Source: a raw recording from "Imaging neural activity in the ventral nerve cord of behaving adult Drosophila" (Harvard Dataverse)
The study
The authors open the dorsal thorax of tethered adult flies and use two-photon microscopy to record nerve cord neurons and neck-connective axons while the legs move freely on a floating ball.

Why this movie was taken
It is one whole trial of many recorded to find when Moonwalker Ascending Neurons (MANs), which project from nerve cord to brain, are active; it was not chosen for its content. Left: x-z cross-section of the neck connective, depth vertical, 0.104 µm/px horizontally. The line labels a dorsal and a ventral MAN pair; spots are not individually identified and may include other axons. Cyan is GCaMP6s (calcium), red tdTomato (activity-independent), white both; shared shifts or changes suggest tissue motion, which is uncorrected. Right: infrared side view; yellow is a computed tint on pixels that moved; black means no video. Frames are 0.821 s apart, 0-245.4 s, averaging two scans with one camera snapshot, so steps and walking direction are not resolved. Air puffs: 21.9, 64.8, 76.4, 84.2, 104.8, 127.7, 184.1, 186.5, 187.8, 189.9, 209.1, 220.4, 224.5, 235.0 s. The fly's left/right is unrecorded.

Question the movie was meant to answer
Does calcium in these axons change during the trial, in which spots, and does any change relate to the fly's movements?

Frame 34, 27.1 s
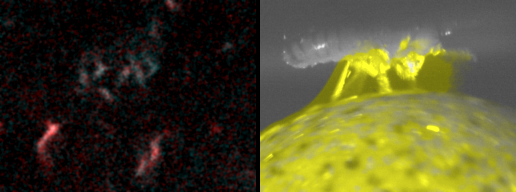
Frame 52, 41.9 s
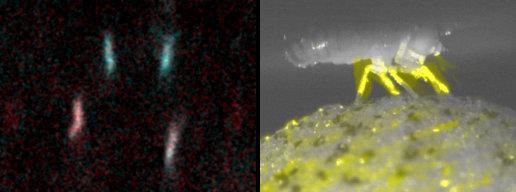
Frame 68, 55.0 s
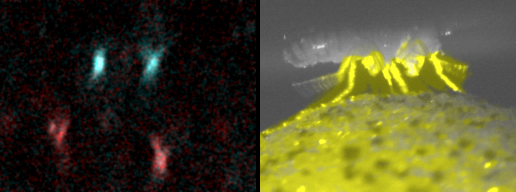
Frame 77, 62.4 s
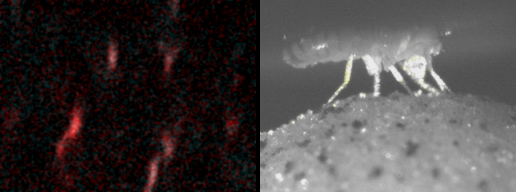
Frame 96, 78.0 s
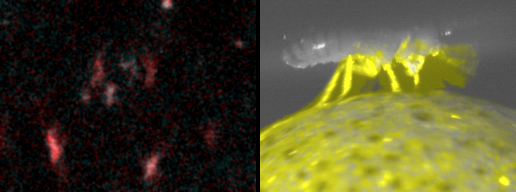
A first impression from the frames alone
Dorsal MAN calcium often rises when the legs keep working but the ball slackens. Seen: GCaMP6s gains in both dorsal profiles, without matching tdTomato, accompany checked stepping at 23.8, 41.0, 82.1, 91.9, 142.0 and 178.1 s. The rises at 157.6 and 195.3 s are exceptions. Leg effort that turns the ball little is what pushing or reversing direction would look like. Known: recordings from this line reported MANs most active in pushing and backward walking (PMC10076225). Inference: the pair may report effort or a reversal rather than speed or stopping. Direction is unreadable here.

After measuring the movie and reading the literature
Moonwalker axons often brighten when stepping falters
In this fly, two paired axons running from nerve cord to brain often brighten when leg movement dips while the ball is still turning, which fits, without proving, the published finding that they are active when a fly pushes its legs down on the ball.

Moonwalker Ascending Neurons carry signals from the leg-controlling nerve cord to the brain. The first reader saw the dorsal pair brighten while the legs worked but the ball slackened, and suggested effort or reversal.

What cannot be tested comes first. Signed ball velocity, joint angles and force are absent, so pushing, braking and reversal cannot be separated. And two checks came out against the finding as written: a slackened ball lies beside 9 of 14 onsets when 7.1 are expected from other moving frames (p=0.21), and the ball is, if anything, more active around onsets than in shifted controls.

The calcium itself is real. At all eight named times dorsal green rose 1.7 to 4.1-fold while red stayed within 0.9 to 1.2-fold. Left and right rise together (r=0.93). Clipping and shared tissue motion cannot produce that.

What does stand out in this fly is the legs. They go on moving, but less: among frames with a moving ball, leg tint is lower at onsets than elsewhere (0.581 against 0.642, p=0.002), and 13 of 14 onsets lie beside a frame with quiet legs on a moving ball, against 6.7 expected. Taken forward in time, 17 of 24 such frames were followed by a rise, against 25 of 90 frames of continued movement and 1 of 6 near-stops. So stopping is not the trigger, yet many rises need no dip and some dips bring no rise. The category was chosen after seeing the traces.

It does not generalise firmly. The quiet-leg association is significant in none of three other movies from two flies, though fly 4 leans the same way (5 of 9 against 17 of 101). Ball slackening is firm in one of three, borderline in another and absent in the third. The motion tint saturates in 62% of moving frames, so the behavioural link could partly reflect how the tint was computed and sampled.

The simplest explanation is published for this dataset: dorsal-pair events accompany rapid bimodal ball rotations as flies extend all six legs and push down (PMC6197219). A later study found MANs encode pushing and backward walking most prominently (PMC10076225). Legs held against the ball would move few pixels, which fits, but this step is inference, and a crude measure of ball displacement did not support it.

Verdict: genuine calcium events, a behavioural description that needs correcting, and a broadly plausible interpretation already in print. What is left is one post hoc count in one fly.

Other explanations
1. Reversal or backward walking (about 20%, may coexist with pushing). For: PMC10076225 reports MAN encoding of pushing and backward walking; the source's ball rotations are bimodal. Neither for nor against here: direction cannot be read.

2. Halting or forward-walk suppression (about 10%). For: connectome simulations have MAN suppress walking-promotion neurons; near-stop follows the 82.1 s onset. Against: near-stops brought a rise in only 1 of 6, and rest has the lowest ratio (0.47).

3. General movement or arousal (about 7% as sole cause). For: ratio correlates 0.31 with ball motion; rises do occur in continued movement, 25/90. Against: steady movement at 27.9-39.4 s has ratio 0.59 and at 132.2-140.4 s 0.74 with ball 1.00 and legs 0.71-0.72. These are lower than high phases, not as low as rest.

4. Tissue motion or display artefact as the cause of the green rises (under 3%). For: green and red correlate 0.62; my first event detector picked shared dimming. Against: green doubles while red rises 10%.

5. Air puff: only the 23.8 s rise follows a puff within 5 s (1.9 s), so 1 of 6 named rises.

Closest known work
Nearest: PMC6197219 (opened). Same line and the dataset of this trial; dMAN events go with pushing and bimodal rotations. Left as new: only the onset count of quiet legs on a moving ball, which did not reach significance in the other movies.
PMC10076225 (opened): MANs encode pushing and backward walking most prominently and forward walking more weakly. The first reader cited it correctly. Differs: OpGCaMP6f and classified behaviours.
PMC11446846 (opened): other ascending neurons (BRK) raise leg-joint resistance and halt walking; MAN only simulated, in the passages read.

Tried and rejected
Legs-minus-ball against circular shifts (percentiles 0.000, 0.369, 0.424, 0.014 for main, fly1_1620, fly1_1606, fly4) is confounded, because the index is negative whenever the fly moves; replaced by movement-matched draws, where p is 0.000, 0.234, 0.621, 0.147. Those draws do not preserve time structure; circular shifts do, and for leg tint on a moving ball give p=0.015, 0.81, 0.014, 0.060.
Smoothed-red ratio for event detection selected shared dimming; replaced by a per-frame ratio. Ball texture: noisy. Ball-edge height: no significant shift.
'Dark for a second after walking starts' (22.2-23.0 s) is dropped as evidence: indicator and sampling delay could give it.
Partial movement has a higher median ratio than full movement in main (1.24 v 1.00) and fly4 (1.92 v 1.41), not in fly1 (0.81 v 0.83; 0.52 v 0.52).
Could processing have produced it? The green rise: no; clipping is 0 to 0.4% of dorsal pixels at the eight named frames, up to 5% elsewhere, and would understate peaks. The behavioural link: possibly. The ball tint is at least 0.99 in 62% of moving frames, counts moved pixels and not speed, and a single snapshot every 0.82 s blurs the order of events. Two-scan averaging and uncorrected motion add noise to onset times. Thresholds are mine; several tests were run uncorrected. In fly1 the two large spots were taken as the dorsal pair by layout.

